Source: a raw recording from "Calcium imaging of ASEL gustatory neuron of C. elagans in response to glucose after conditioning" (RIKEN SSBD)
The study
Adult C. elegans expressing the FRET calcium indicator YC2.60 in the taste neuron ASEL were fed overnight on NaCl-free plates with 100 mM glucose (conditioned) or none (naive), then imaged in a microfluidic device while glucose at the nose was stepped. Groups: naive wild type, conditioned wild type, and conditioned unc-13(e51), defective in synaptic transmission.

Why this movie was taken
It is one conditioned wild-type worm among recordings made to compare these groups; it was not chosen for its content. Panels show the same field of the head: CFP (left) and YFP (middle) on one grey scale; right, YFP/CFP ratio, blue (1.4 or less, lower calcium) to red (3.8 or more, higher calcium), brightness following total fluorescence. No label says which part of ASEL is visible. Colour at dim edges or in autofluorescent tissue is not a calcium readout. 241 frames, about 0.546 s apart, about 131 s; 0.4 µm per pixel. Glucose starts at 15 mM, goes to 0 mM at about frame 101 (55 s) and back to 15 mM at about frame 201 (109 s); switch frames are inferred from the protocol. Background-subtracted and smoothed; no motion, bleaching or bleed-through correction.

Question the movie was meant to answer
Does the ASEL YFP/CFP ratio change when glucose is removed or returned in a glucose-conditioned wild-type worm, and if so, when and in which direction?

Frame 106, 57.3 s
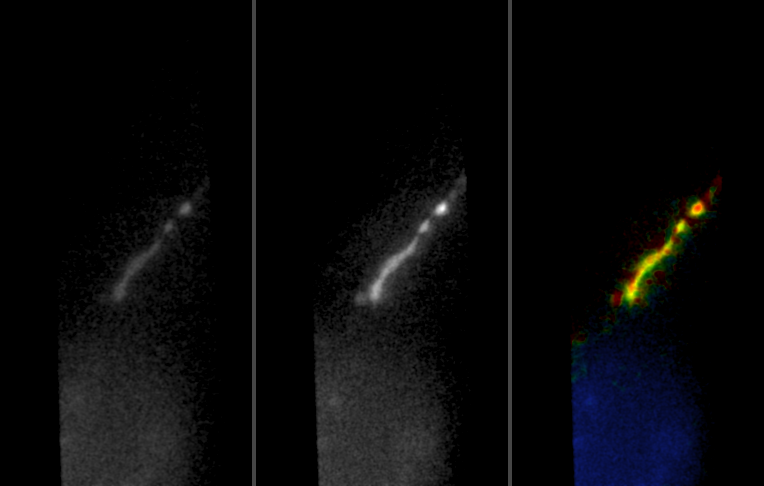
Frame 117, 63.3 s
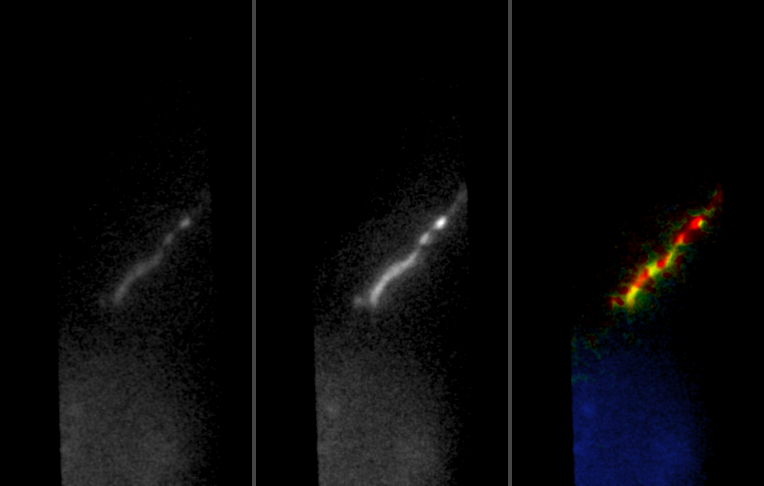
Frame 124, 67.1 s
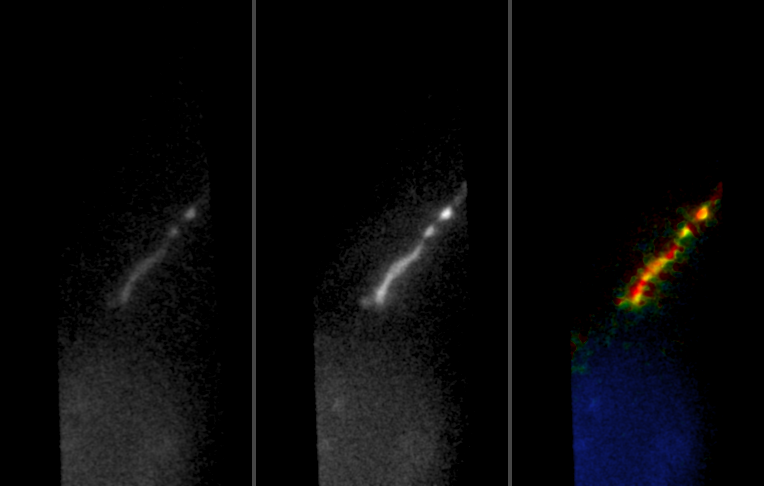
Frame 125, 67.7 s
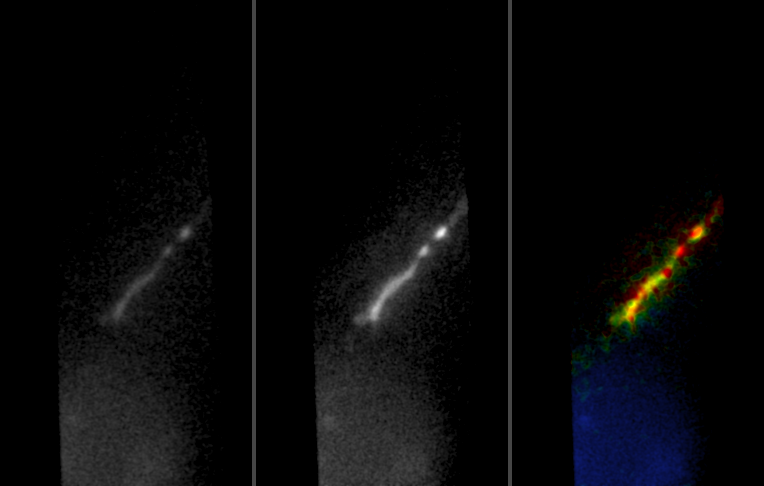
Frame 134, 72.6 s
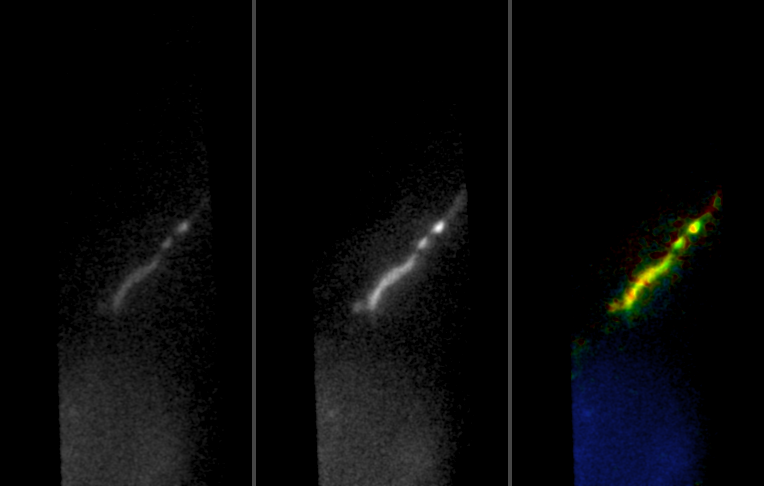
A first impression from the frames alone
Glucose absence holds ASEL calcium high for about 54 s with only partial adaptation. Seen: the ratio jumps at the inferred removal, peaks at about 60-66 s, relaxes by about a fifth of its rise by 72 s, then stays well above its earlier level until glucose returns. Known: ASEL is usually described as responding to NaCl increases, so an off-type, tonic response to a sugar is unexpected. Inference: after conditioning ASEL may report glucose absence for as long as it lasts, rather than only the moment of change. In the one naive worm compared, the rise sagged within about 20-30 s, so conditioning may prolong the response rather than create it. One worm per comparison cannot settle that.

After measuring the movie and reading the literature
Worm taste neuron stays active while sugar is absent
When sugar is taken from a sugar-raised worm's nose, a taste neuron's calcium signal jumps within seconds and in this worm stays raised, sagging partway, until sugar returns; this is real, but the study these recordings appear to come from already reports it.

The tests that would settle cause (flow-only, glycerol-only, a longer glucose-free period) are not among these movies, so this report establishes timing, not mechanism.

ASEL is usually introduced as a neuron that reports rising salt. In this glucose-conditioned worm its calcium ratio climbs when glucose leaves the nose and stays up until glucose returns. The first reader described this accurately. The ratio rose from 2.20 to 3.65, half-way at frame 103, never fell below half in frames 106-200, and fell half-way by frame 204. All three segments did this. The rise and the fall each exceeded every sham step (0 of 76 and 0 of 75). The peak was at frame 110-118, and 64-81% of the rise remained at the end, depending on the mask, with a slow downward drift.

Processing is an unlikely cause. CFP fell as YFP rose in 6 of 6 movies with fixed-area masks, the choice of channel for the mask made little difference, and movement predicted almost no jump. Display gamma, 8-bit rounding and clipping limit the exact amplitudes. Still frames were an excerpt, but all 241 frames were measured.

The rise at removal occurred in 6 of 6 movies, naive and unc-13 included. Persistence at about half or more was seen in 4 of 6. A drop locked to glucose return was seen in only 3 of 6, and in neither naive worm. One conditioned worm oscillated and kept 17% of its rise; one naive worm's evoked peak was below its own earlier spontaneous transient. Late fractions overlap between groups (conditioned 0.75, 0.56, 0.17; naive 0.52, 0.40; unc-13 0.72), so these movies do not show that conditioning prolongs the response.

The likely source paper, PMC10503759, does speak to that. It states that ASEL calcium remained high while glucose was low and dropped rapidly on return, that initial activation did not depend on conditioning, and that the average during low glucose was significantly higher after conditioning (naive n=14, conditioned n=13). unc-13 mutants responded equally. Opposite signs for salt and glucose are central to its Discussion. Removal of benzaldehyde also activates ASEL, through AWC (PMC4577979).

The imaging buffer was brought to 350 mOsm with glycerol, which weakens an osmotic explanation, though glycerol itself may then change at the switch; that is inference.

What is left is small: per-worm residual fractions, and whether conditioning slows adaptation or simply raises the mean. The group recordings could answer that; these six cannot. Observation confirmed; the main interpretation is already in print.

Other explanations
1. Optical artefact (focus, motion, bleed-through): about 2%. For: tens of pixels of jitter in main, no channel correction. Against: CFP fell and YFP rose in 6 of 6 with fixed-area masks; position predicts a jump of 0.03 or less in 6 of 6. With the earlier unstable threshold masks two movies were not reciprocal: naive WT_9 lost both channels and conditioned WT_11 kept CFP flat.
2. Osmotic response to losing 15 mM solute: about 5%. Against: imaging buffer adjusted to 350 mOsm with glycerol. Untested in these movies.
3. Flow/valve or compensating glycerol change: about 8%. For: no flow-only control in the passages read; if each buffer was adjusted, glycerol rises as glucose falls (inference). Against: in 3 of 6 the two switches give locked steps of opposite sign, which a bare flow pulse would not. Glycerol is not excluded.
4. Relay from another neuron, as for ASEL and benzaldehyde (PMC4577979): about 10%. Against: the 1 unc-13 worm opened responds (peak/R0 1.80), and the paper finds the mutant group (n=12) equal to wild type. Neuropeptides not excluded.
5. Spontaneous activity: about 1% for the rise, since 0 of 76 sham steps match it in any movie. But it contributes to the later signal in conditioned WT_11 and naive WT_9: in naive WT_9 the evoked peak (2.91) is below its own earlier transient (3.07), and only 3% of gap frames exceed the pre-switch maximum.

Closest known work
PMC10503759 (opened): same neuron, sensor, step, groups and conclusion, including sustained calcium during low glucose and the conditioning effect. What is left as new is only per-worm description: the residual fraction, and that the return drop is locked in 3 of 6 movies.
PMC4577979 (opened): ASEL activated by removal of benzaldehyde, dependent on AWC; different stimulus, secondary response.
PMC6401061, PMC6333676 (not opened): ASEL responses to NaCl; different stimulus.

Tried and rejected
Threshold masks were unstable in conditioned WT_11 and naive WT_9 (area SD 1528 and 510 px; they gave naive WT_9 a misleading late fraction of 1.03); fixed-area masks replaced them, though the naive WT_9 mask still included dim pixels in one displayed frame.
'The signal ends when glucose returns' as a general statement: narrowed. Half-fall came before f201 in conditioned WT_11 (f196), naive WT_9 (f196), naive WT_1 (f196, 400 px; f206, 100 px) and unc-13 (f200, 400 px; f201, 100 px), because of decay or oscillation; the f201 step was matched by in-gap sham steps in 8, 12 and 24 of 75 cases in the first three.
A conditioning-specific undershoot after return: end/R0 0.75, 0.60, 0.71 conditioned, 0.87 unc-13, 1.07 and 0.83 naive; does not separate groups.
Gut ratio drifted up after return in 5 of 6 movies (for example 1.22 to 1.32 in main) and down in conditioned WT_11, so the end level may carry a small background error.
unc-13_4 and conditioned WT_8 not opened (limit of five).

